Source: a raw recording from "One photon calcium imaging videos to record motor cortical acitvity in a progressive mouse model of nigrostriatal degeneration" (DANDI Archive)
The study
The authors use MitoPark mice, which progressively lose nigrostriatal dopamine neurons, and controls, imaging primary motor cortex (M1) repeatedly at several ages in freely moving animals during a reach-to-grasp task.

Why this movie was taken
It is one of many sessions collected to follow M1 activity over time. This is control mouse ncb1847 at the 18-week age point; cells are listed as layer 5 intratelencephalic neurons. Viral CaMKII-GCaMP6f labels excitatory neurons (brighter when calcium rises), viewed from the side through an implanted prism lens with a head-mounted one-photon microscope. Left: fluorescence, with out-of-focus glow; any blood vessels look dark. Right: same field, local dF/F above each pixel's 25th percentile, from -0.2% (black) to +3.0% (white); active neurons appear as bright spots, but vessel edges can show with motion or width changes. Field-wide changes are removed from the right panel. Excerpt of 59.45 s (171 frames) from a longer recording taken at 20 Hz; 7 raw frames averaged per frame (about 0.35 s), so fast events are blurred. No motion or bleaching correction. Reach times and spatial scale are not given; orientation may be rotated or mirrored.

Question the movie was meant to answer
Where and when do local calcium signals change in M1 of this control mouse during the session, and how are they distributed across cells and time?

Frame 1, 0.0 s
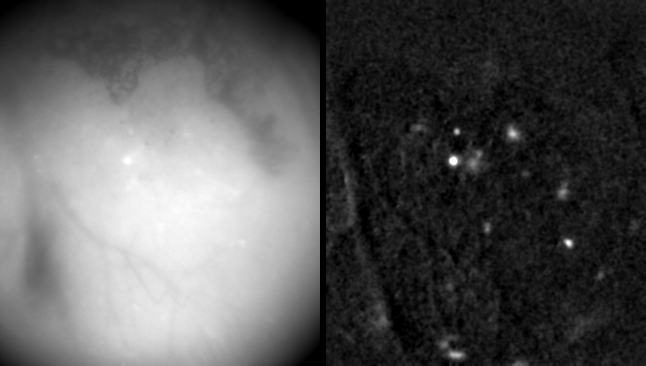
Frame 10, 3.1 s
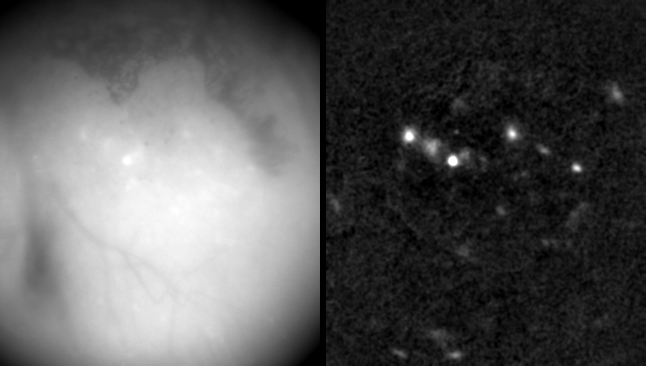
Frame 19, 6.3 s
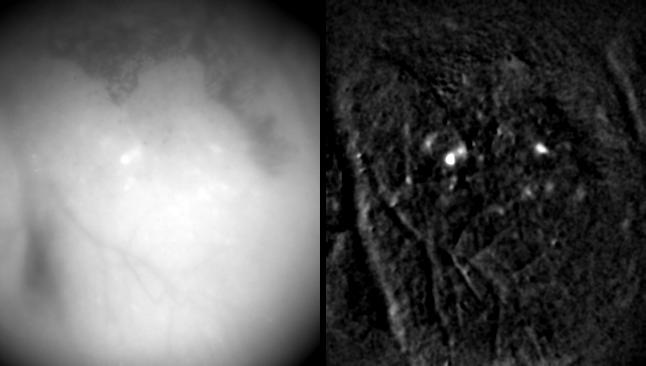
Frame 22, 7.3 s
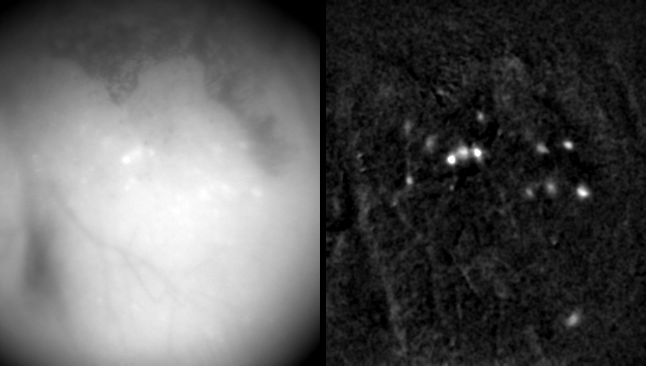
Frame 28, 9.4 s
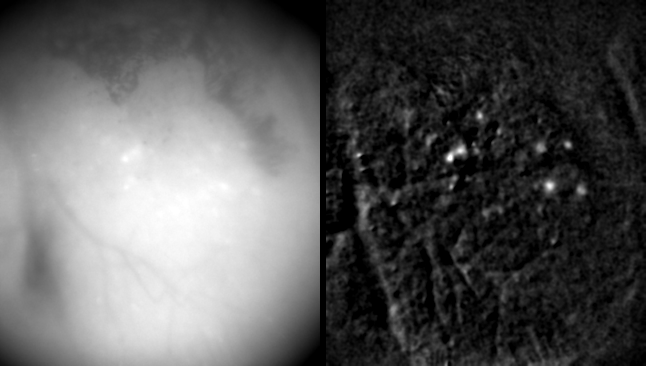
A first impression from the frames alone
The opening active set appears to return about 50 s later. Compared by position, several sites active at 0-3.1 s are active again at 50.7-52.5 s: the brightest cell, its tiny companion, the lower central cell and the lower-edge spot first. The hazy patch and the cell toward the dark tissue are seen again slightly later. The hazy patch also follows the brightest cell in the opening (faint at 1.4 s, stronger at 3.1 s). The notes linked only the brightest site. Inference: a recurring ensemble driven by a repeated behaviour or input. Main confound: vessel edges have similar polarity at 0 and 50.7 s, so one tissue position could reveal the same fixed features. Against this, 33.2-33.9 s shows similar polarity without most of the set, and the brightest cell is strong at 3.1 s with almost no edges. The cell-to-cell order is not exact, and other opening cells do not return.

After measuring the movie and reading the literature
Six bright spots light again 50 seconds later
Six of the 19 spots active at the start of a one-minute clip of mouse motor cortex were active again about 50 seconds later, but that overlap is not reliably more than chance, and only two of the six were shown to switch on together repeatedly.

Neurons in motor cortex often fire in groups. Does the group seen at the start of this clip return 50 seconds later? The key test, whether a repeated action drives it, cannot be run: no reach times or video are supplied. The fair statistical test, the largest overlap between any two distant epochs, passes p<0.05 in only 1 of 12 circular-shift settings and 1 of 6 swap settings.

What is seen is sound. Six of six named spots rise again at frames 143-153 by 1.2-2.4% dF/F, over ten times the noise. An automatic search picked the same six as those shared by both epochs. Tissue motion gives at most 0.08%.

What it means is narrower than a returning ensemble. Only 6 of 19 opening sources return, where unrelated choice from 22 active later would give 4.0. The two epochs are the most overlapping distant pair in 11 of 12 settings, and their overlap beats a null that preserves activity in 3 of 6. Yet results fade at stricter thresholds (17), and in one setting the overlap is 2 against 1.4 (20). No other movie of 5 shows a whole-set return on overlap counts (14, 20). The order of firing is not repeated (20).

One part survives. The tiny source and the lower central cell, about 104 pixels apart, start together in 4 of 4 detected onsets, two of them outside the two epochs, in 15 of 15 settings (3 of 3 onsets in the strictest; p 0.00-0.02). Tiny also has a slow rise at 31-33 s without its partner (9). Their relative size changes, against an optical ghost, though one neuron with two compartments is not excluded (9, 18). A matching pair statistic appears in 2 of 5 other movies (29); synchrony above shuffles appears in 4 of 5, MitoPark included (17), so this is not a mark of health or disease. A proposed second subgroup of bright, hazy and dark-ward cells is withdrawn: its correlation drops to 0.25-0.57 without the opening (30).

Could processing have produced it? The pair has the same onset frames in the unregistered supplied panel (30), so registration did not. Averaging 7 frames merges events within 0.35 s, so 'together' means only that, and order inside it is unknown. The excerpt begins with the cells already active, which hides the opening's onsets, and one minute holds only one return. The blur removes field-wide change but not shared local glow; focus shifts were not tested.

Recurring ensembles are known, nearest in mouse visual cortex (PMC8376248) and, as task-aligned layer 5 timing, in motor cortex (PMC10601372). The source preprint measures pair correlation but, in the text read, not this (13, 15, 19, 24). What is left is one example in one control clip.

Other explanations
1. Vessel edges or a fixed tissue offset: excluded as the cause in x and y; motion alone gives at most 0.08% against 1-3.5%; under 2%. Focus change along the optical axis was not tested separately. 2. Chance overlap of two busy epochs: not excluded for the six-site set (expected 4.0 by hypergeometric, observed 6); about 55-60%. For the pair, about 10%, since the site list was chosen by the reader but the pair was tested against the best of all eligible pairs. 3. Tiny and lower-central are one neuron: amplitude ratio runs from about 1.8 at 0 s to about 0.5 at 44 s, decays differ, and tiny has an unmatched slow rise at 31-33 s; this argues against an optical ghost, and leaves one neuron with separate compartments at about 15%. 4. Crosstalk of bright into hazy: 24 px apart, 13-15 px wide; hazy lags by 5 frames, so not the whole cause, though some shared glow is possible and could raise their correlation. 5. General arousal or movement recruiting many cells: untested, and consistent with the excess of synchronous distant pairs in 4 of 5 other movies, including both MitoPark movies.

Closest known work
Nearest, opened: PMC8376248, ensembles in mouse V1 layer 2/3 recur in spontaneous activity beyond circular-shift surrogates and persist for weeks; same phenomenon and null, but many repeats and two-photon. Opened: PMC13252005, the source preprint; same animals and pairwise correlation, no recurrence of a set. Opened: PMC10601372, M1 layer 5a IT neurons with reproducible task-aligned timing in a lever-pull; same class and area, head-fixed. Not opened, abstract openings only: PMC9620742 (layer 5B push/pull), PMC12192352 (macaque deep-layer microendoscopy). Left as new: only one distant co-onset pair in one clip in freely moving M1, which is a new example and not a new principle.

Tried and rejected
Population similarity of the opening to later windows: best nonlocal match at frame 144 but r only 0.12. Default maximum-overlap test: 7 at windows 1 and 145, p=0.063. Swap null: with 9-frame blocks and onset counting the overlap is 2 against 1.4, p=0.44. At the strictest activity threshold only 3 of the set remain shared (p 0.14-0.82). Power control: 6 inserted cells in a quiet window give median hypergeometric p 0.006, 4 give 0.057, so a set of six can be missed in busy windows. Mean correlation of the six is 0.51 (no shift of 2000 as high) and of the first subgroup 0.76 (p=0.002), but the sites were chosen for co-activity, so these are circular; between the windows 14 of 15 pair correlations are 0.25 or less, only tiny/lower-central (0.63) staying. Subgroup 1: withdrawn. Repeated firing order: rejected. Onset synchrony above shuffles in 4 of 5 other movies: not specific. Same cells at 16 weeks: inconclusive.

